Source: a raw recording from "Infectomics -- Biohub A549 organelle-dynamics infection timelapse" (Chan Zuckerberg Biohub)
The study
Live human lung adenocarcinoma cells (A549) carrying a fluorescent organelle reporter are imaged over time on Mantis, a label-free and light-sheet microscope, uninfected or infected with Zika or dengue virus (both MOI 5 here). The collection pairs label-free images with an organelle marker and an infection sensor to follow cells during infection.

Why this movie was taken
It is one field of an uninfected control well (B4; no virus or vehicle added), for comparison with infected wells. Top: fluorescence, green = G3BP1 (cytosolic; gathers in stress granules), magenta = mCherry viral infection sensor. From general knowledge, not the record, such sensors are anchored in the endoplasmic reticulum and move into the nucleus once cut by the viral protease. Bottom: label-free phase of the same field, one plane. 44 frames, 27.6 min apart, from 4 h to 23.8 h after the other wells were infected (taking the archive's time as the first frame); 0.183 µm per pixel. The fluorescence projection may not span the full cell depth; gamma is 0.7, contrast is fixed and the brightest parts can saturate. Bleaching, drift and focus are uncorrected. Fields of one well can overlap. The recording was not chosen for any event.

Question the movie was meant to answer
Without virus, how do G3BP1, the sensor and the cells' appearance behave over about 20 h, and does anything change?

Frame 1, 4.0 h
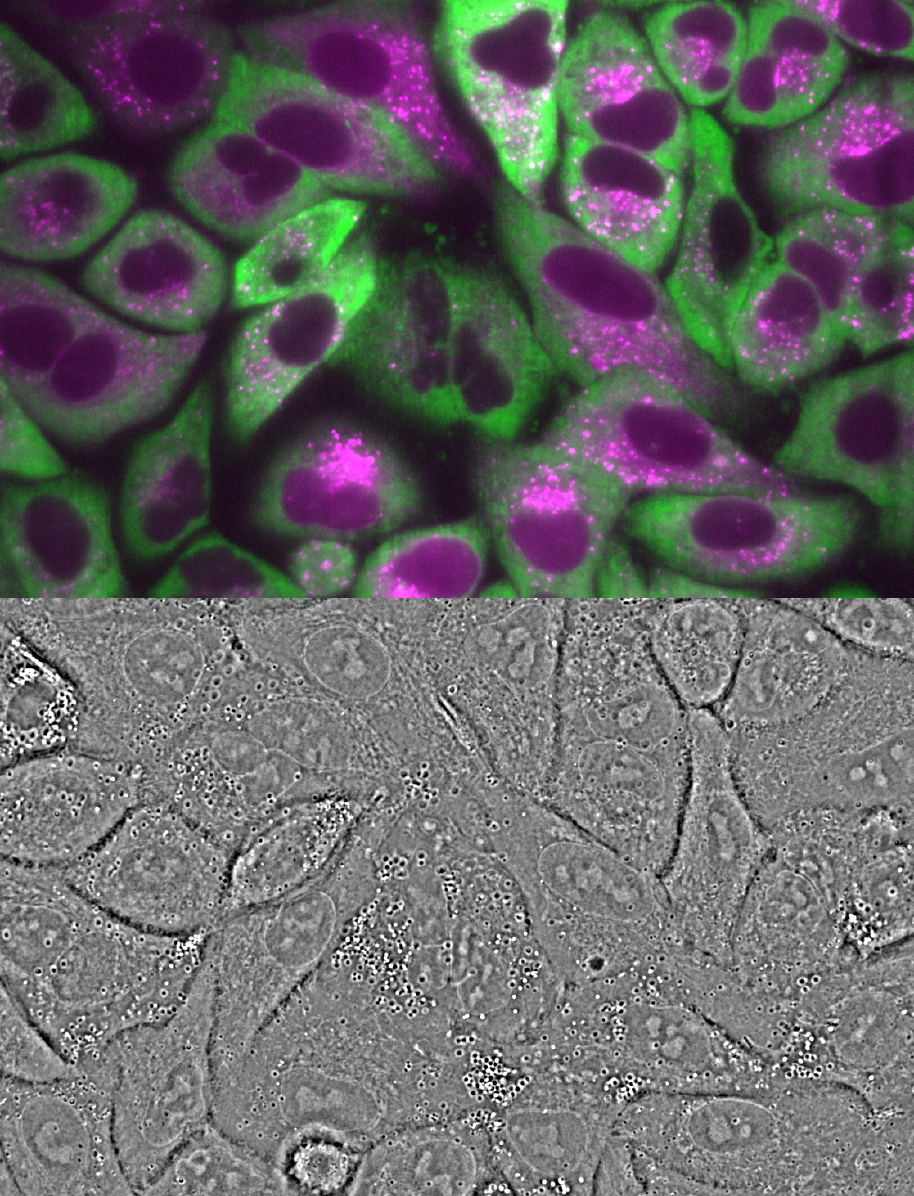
These A549 cells, an epithelial line from human lung adenocarcinoma, form a nearly closed sheet at rest, with no sign of a stress response. G3BP1 is an RNA-binding protein that, in stressed cells, condenses with stalled mRNAs and their bound ribosomal subunits into stress granules when translation initiation is blocked. Here it stays diffuse in the cytosol and out of the nuclei, without distinct granules. Its level varies widely between neighbours, probably reflecting reporter expression and cell thickness.

The viral sensor should stay out of the nucleus until a viral protease cuts it, yet many of these uninfected cells already hold faint, even nuclear mCherry, mostly about 0.7–0.8 of the level around the nucleus and about four times that of cells lacking the sensor. That is the baseline any infection call must exceed. Leaky cleavage or free mCherry could explain it; mCherry alone also enters the nuclei of uninfected HeLa cells [PMC13399571]. The sensor's bright puncta, often massed beside the nucleus, are not enriched for G3BP1 and are probably lysosomes or related compartments, where mCherry resists degradation.

Phase shows intact nuclei with prominent nucleoli, and thin cytoplasm spanning areas that look empty in fluorescence. In the centre, two irregular, lobed nuclei lie side by side among abundant refractile droplets or vesicles, in one binucleate cell or two tightly apposed ones. A small, rounded body near the lower edge may be a dying cell or fragment.

The control now tests whether growth, crowding and repeated imaging alone alter this state.

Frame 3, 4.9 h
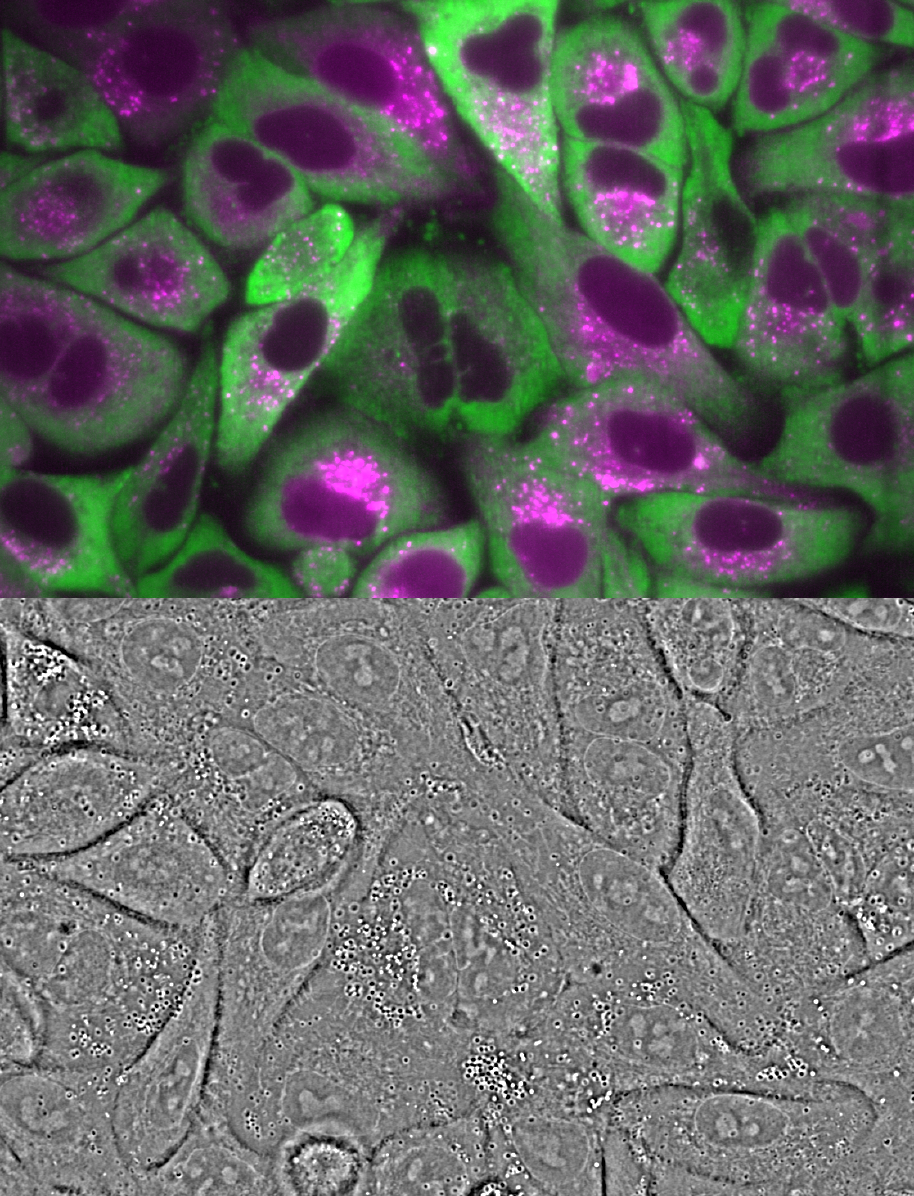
The control sheet stays unstressed but is not static: cells slide and reshape against one another while G3BP1 remains diffuse, with no distinct stress granules. Below the large binucleate cell on the left, a slender neighbour lengthens and narrows, probably reflecting actomyosin-driven motility and pulling or squeezing by neighbours.

The clearest change is in the small, G3BP1-rich cell beside the central lobed-nucleus cell. It withdraws its pointed end and becomes a compact oval, and the small G3BP1-free nuclear area seen at 4.0 h is gone by 4.5 h. Nuclear envelope breakdown on entering mitosis would let G3BP1 fill that space, but no chromosomes or spindle are resolved. Early death, or the cell lifting so its nucleus leaves the imaged depth, fits too.

Sensor puncta rearrange, yet most stay near nuclei, and nuclear mCherry shows no clear rise. The rounded body near the lower edge still holds G3BP1, suggesting it is membrane-bound and not yet lysed.

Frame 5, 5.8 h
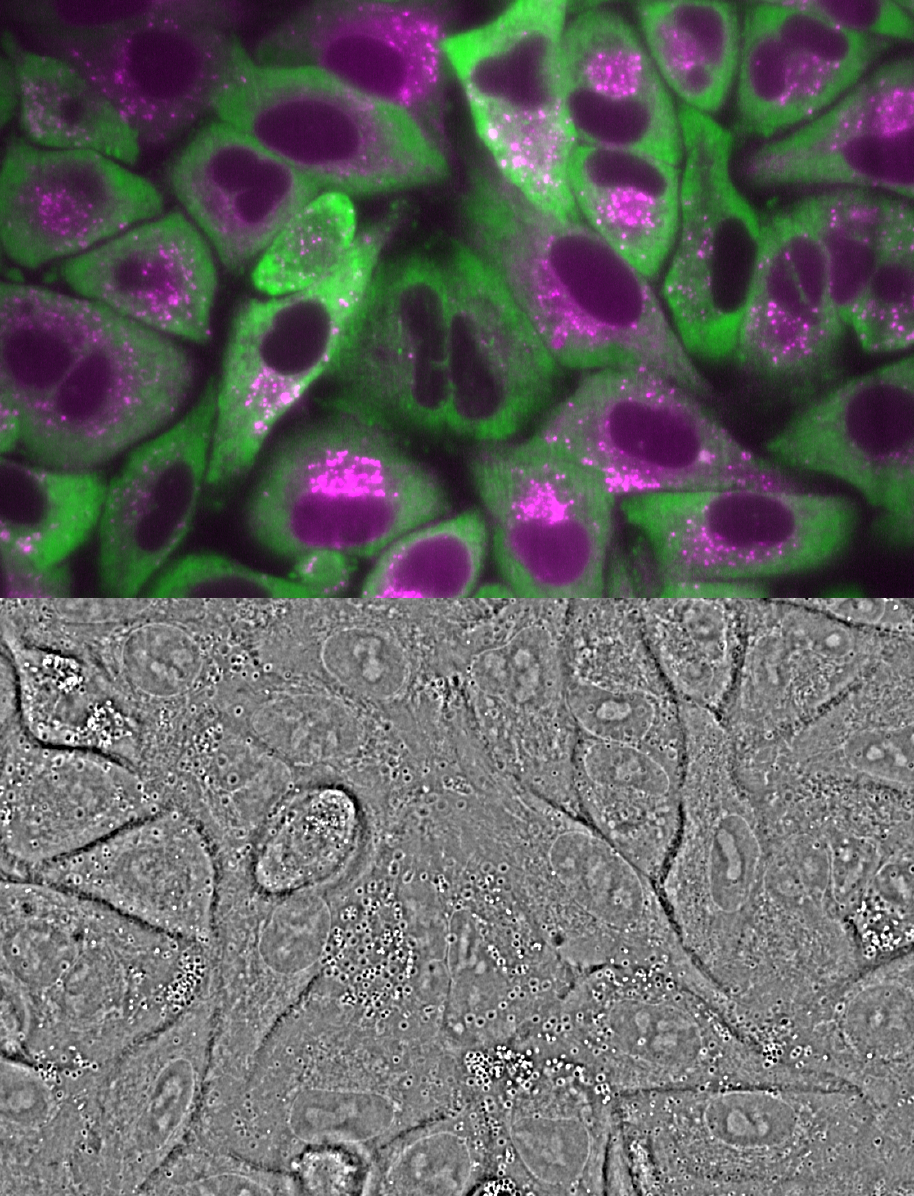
The sheet keeps rearranging without a stress response: G3BP1 stays diffuse, no distinct granules form, and nuclear mCherry does not clearly rise.

The G3BP1-rich oval cell stays compact, with a sharp phase rim, but neither divides nor visibly lyses. Mitosis now looks less likely, since about 1.4 h after its nuclear gap disappeared no metaphase plate or daughters can be seen. A nucleus outside the imaged depth becomes more plausible: in the slender cell on the right, a nucleus that was faint at 4.9 h becomes clearly G3BP1-free by 5.8 h, probably as that cell flattens or shifts in depth. Early death in the oval cell remains possible.

The slender cell at lower left broadens again, so its earlier narrowing was reversible. Nearby, the large cell's nucleus turns with its sensor puncta, which settle into a flat cap along one side; microtubule motors may gather these compartments near the centrosome.

The rounded body at the lower edge becomes irregular and shows less G3BP1, perhaps through shrinkage, leakage or movement in depth.

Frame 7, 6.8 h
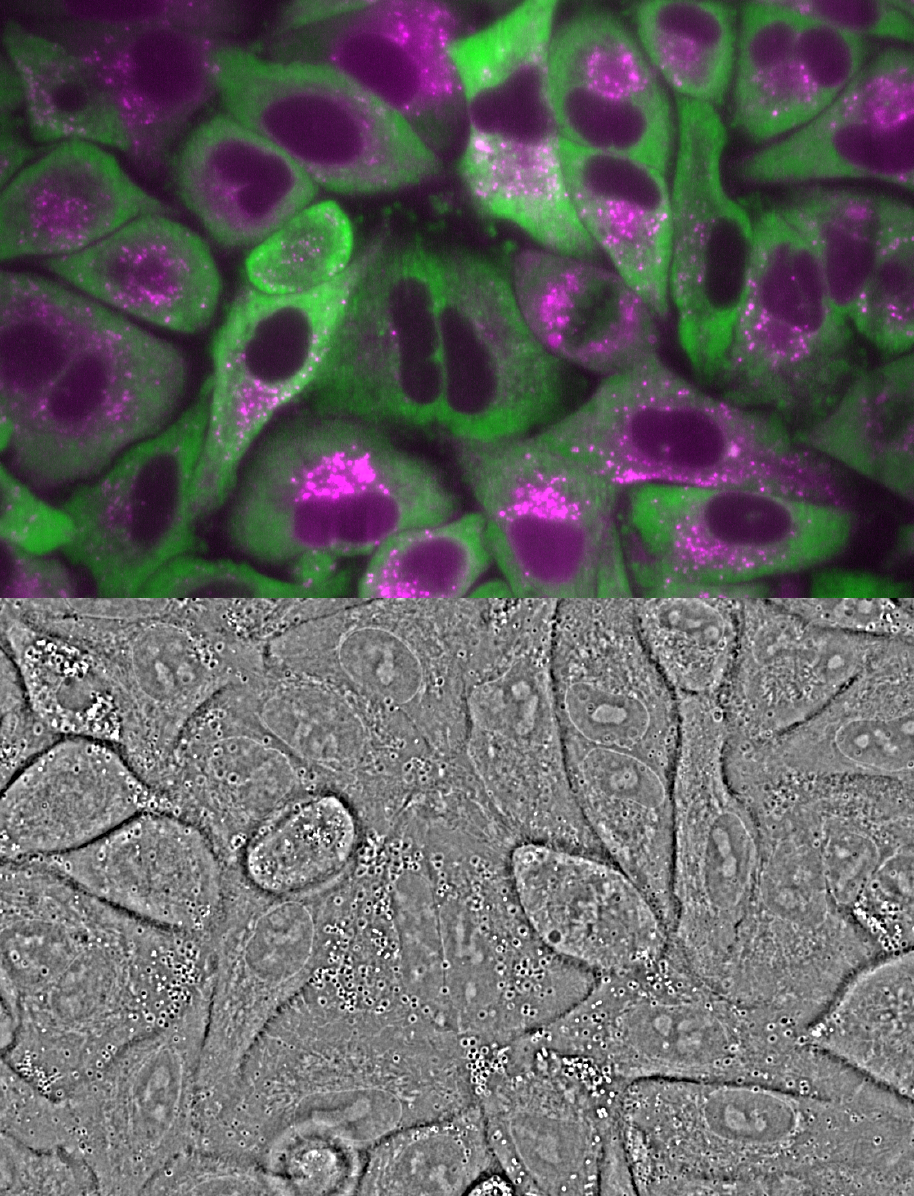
The control sheet is still cycling: the cell just right of the two central lobed nuclei enters mitosis. At 6.3 h it is spread, with an intact nucleus. By 6.8 h it has retracted into a compact oval with a sharp phase rim, and its nuclear outline is gone. G3BP1 and mCherry now surround a diagonal band that excludes both, probably chromosomes on a metaphase plate, with sensor puncta massed on either side, perhaps displaced by the spindle. Nuclear envelope breakdown would release this cell's baseline nuclear mCherry, so losing nuclear signal here need not reflect any change in cleavage. Small G3BP1-containing fragments in the gap beside it have been there since 4.0 h, so they did not come from this rounding; they may be remnants of earlier cell extensions or thin processes.

A cell at the right edge also contracts and loses its nuclear outline, possibly another mitotic entry, but no plate is resolved.

The G3BP1-rich oval cell still shows no plate or daughters, further weakening mitosis there. No stress granules appear, even in the rounded cells.

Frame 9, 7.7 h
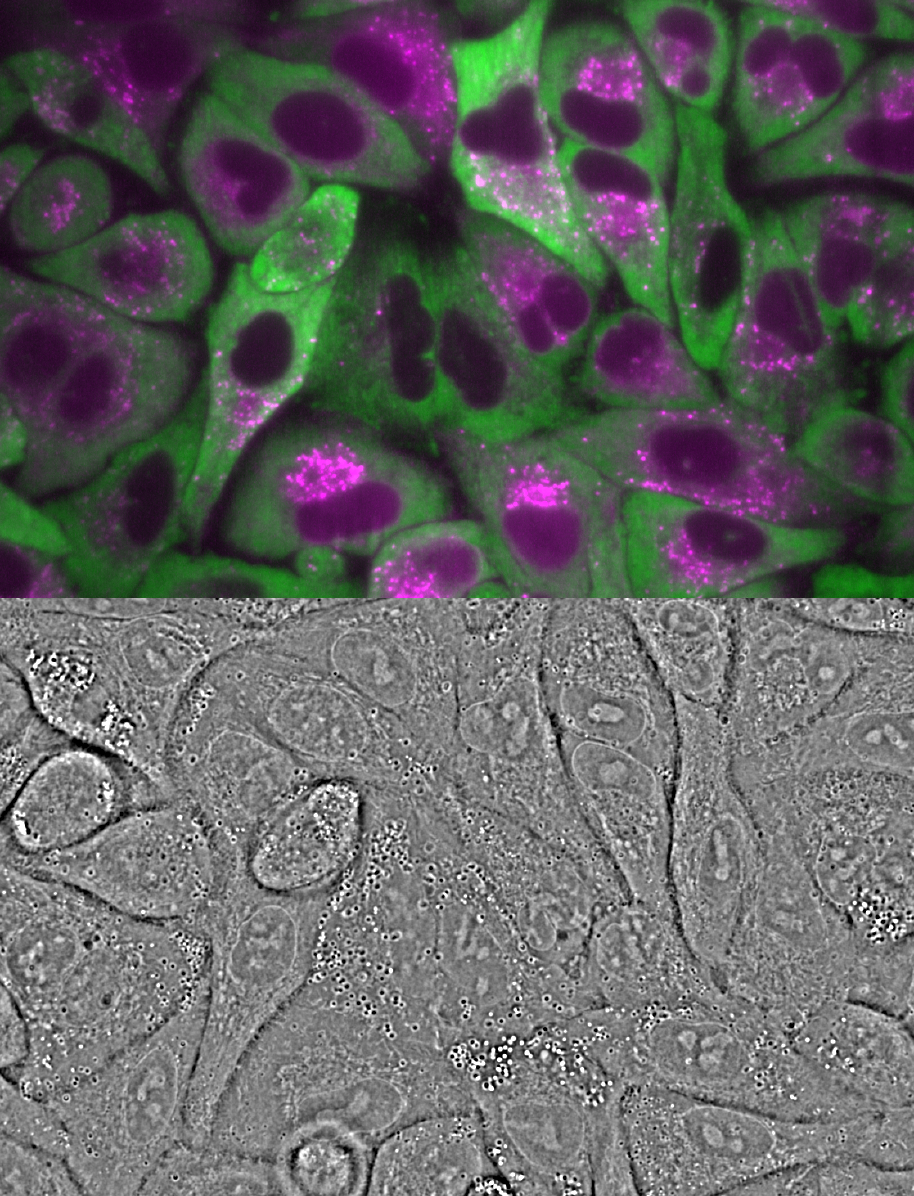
The cell beside the two central lobed nuclei completes division, confirming the mitosis read at 6.8 h. By 7.2 h it has become two rounded daughters with G3BP1-excluding nuclei; by 7.7 h both are flattening back into the sheet. Chromosome separation, cytokinesis and nuclear reassembly therefore all fit within about half an hour. The upper daughter has a split or lobed nuclear profile, perhaps from a chromosome segregation error or uneven reassembly, and receives more sensor puncta.

Diffuse mCherry returns to both daughters' nuclei as they re-form, probably by renewed import of fragments already present. Nuclear sensor can thus disappear and reappear through ordinary division, a false-positive risk for infection calls.

At the right edge, the contracted cell gives way by 7.2 h to a smaller rounded cell with a visible nucleus beside a second rounded cell cut off by the field edge, probably its sister, so this was most likely a division too. At the left, another cell rounds up, but its puncta stay central and no plate is resolved. The G3BP1-rich oval cell remains undivided. Stress granules remain absent.

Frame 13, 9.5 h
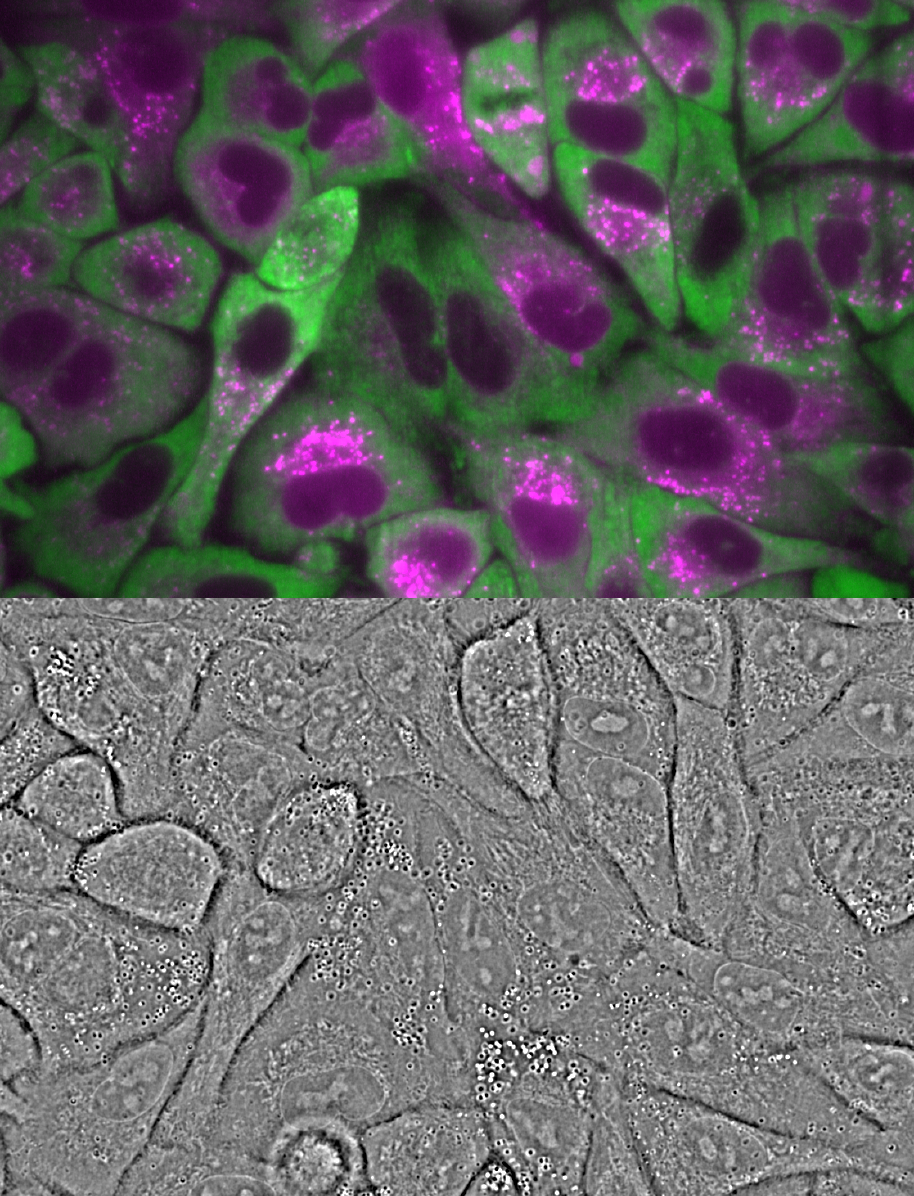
The uninfected sheet keeps proliferating, with two more divisions and another mitotic entry. The spread cell above the G3BP1-rich oval cell still has its nucleus at 8.1 h, is dumbbell-shaped by 8.6 h, and by 9.1 h is two daughters that then flatten. The cell that rounded at the left has given way to two smaller neighbours, so it was probably mitotic after all. By 9.5 h the bright G3BP1 cell near the top rounds up, with a G3BP1-free band, probably its metaphase plate, flanked by sensor puncta.

In the earlier upper daughter, the split nucleus fills out around a narrowing cleft, so some of its lobing probably reflected incomplete post-mitotic remodelling. A small mCherry-positive body emerges beside it, perhaps a nuclear bud, micronucleus or merely a sensor compartment. Its sister moves away and flattens.

The oval cell remains undivided, though a faint G3BP1-poor patch at 8.1–8.6 h favours a nucleus partly outside the imaged depth. Distinct stress granules remain absent, and nuclear mCherry shows no broad rise.

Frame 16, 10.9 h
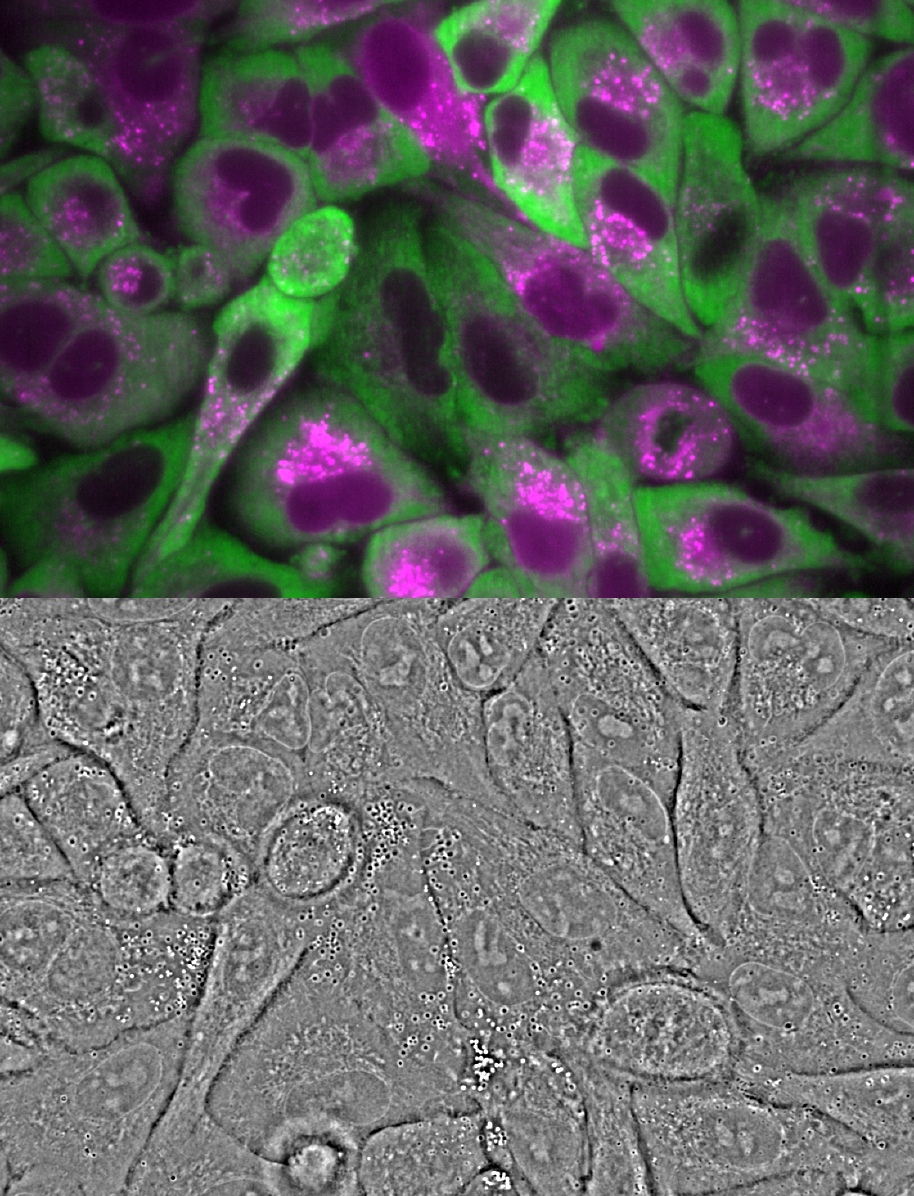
Division continues through the unstressed sheet. The bright G3BP1 cell near the top has two daughters by 10.0 h, confirming its metaphase plate; they regain clear nuclei and flatten by 10.9 h. At the left, another cell rounds at 10.0 h and splits by 10.4 h. One of its small daughters holds most of the sensor puncta, so partitioning can be uneven. By 10.9 h the spread cell right of centre, whose nucleus was intact at 10.4 h, rounds up: puncta ring an irregular zone excluding G3BP1 and mCherry, probably prometaphase chromosomes or a tilted plate.

A dark border, only a thin line in earlier frames, now stands out between the two central nuclei, so they most likely belong to two closely apposed cells rather than one binucleate cell. The earlier upper daughter's mCherry body stays against its nucleus, favouring a bud or micronucleus.

The G3BP1-rich oval shows a small nuclear gap at 10.0 h, lost by 10.9 h, again suggesting depth shifts. No distinct stress granules appear.

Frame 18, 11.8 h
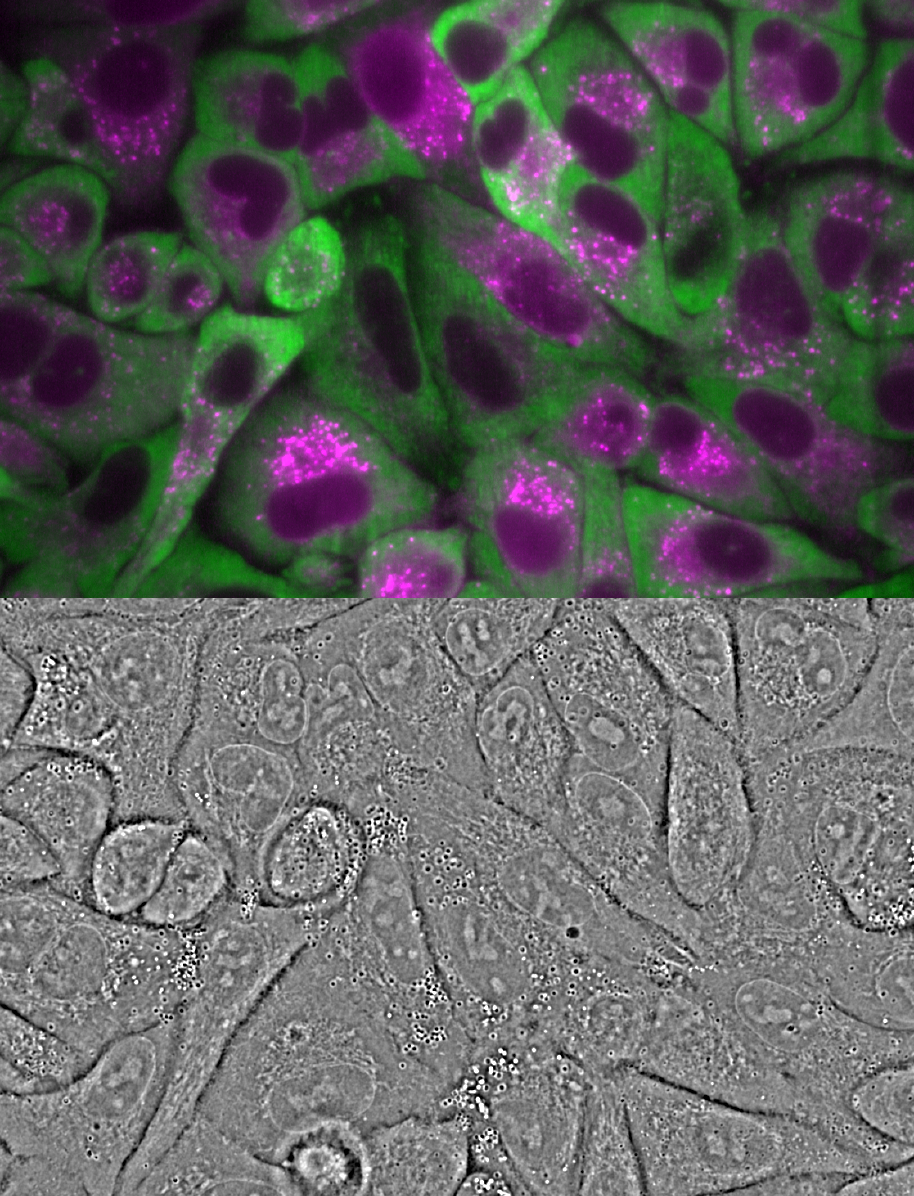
Another division finishes in the unstressed control sheet: the cell that rounded right of centre has two compact daughters by 11.4 h, confirming mitosis. By 11.8 h both are flattening; the right one has a clear nucleus, the left a less distinct one. Both inherit sensor puncta.

The recent pair at the left enlarge as they spread against each other. The daughter that seemed to lack puncta now shows a cluster and faint nuclear mCherry, so my uneven-partition reading may partly reflect depth.

The cleft in the earlier upper daughter's nucleus has largely closed, supporting gradual post-mitotic remodelling, while its mCherry body stays attached. The left of the two central nuclei also becomes smoother and more elongated, so its lobing was reversible, probably caused by forces from the cytoskeleton and neighbours.

The slender upper-right cell draws in its pointed lower end, but its G3BP1-poor nuclear area persists, so mitotic entry is not established. The G3BP1-rich oval stays undivided, and no distinct stress granules form.

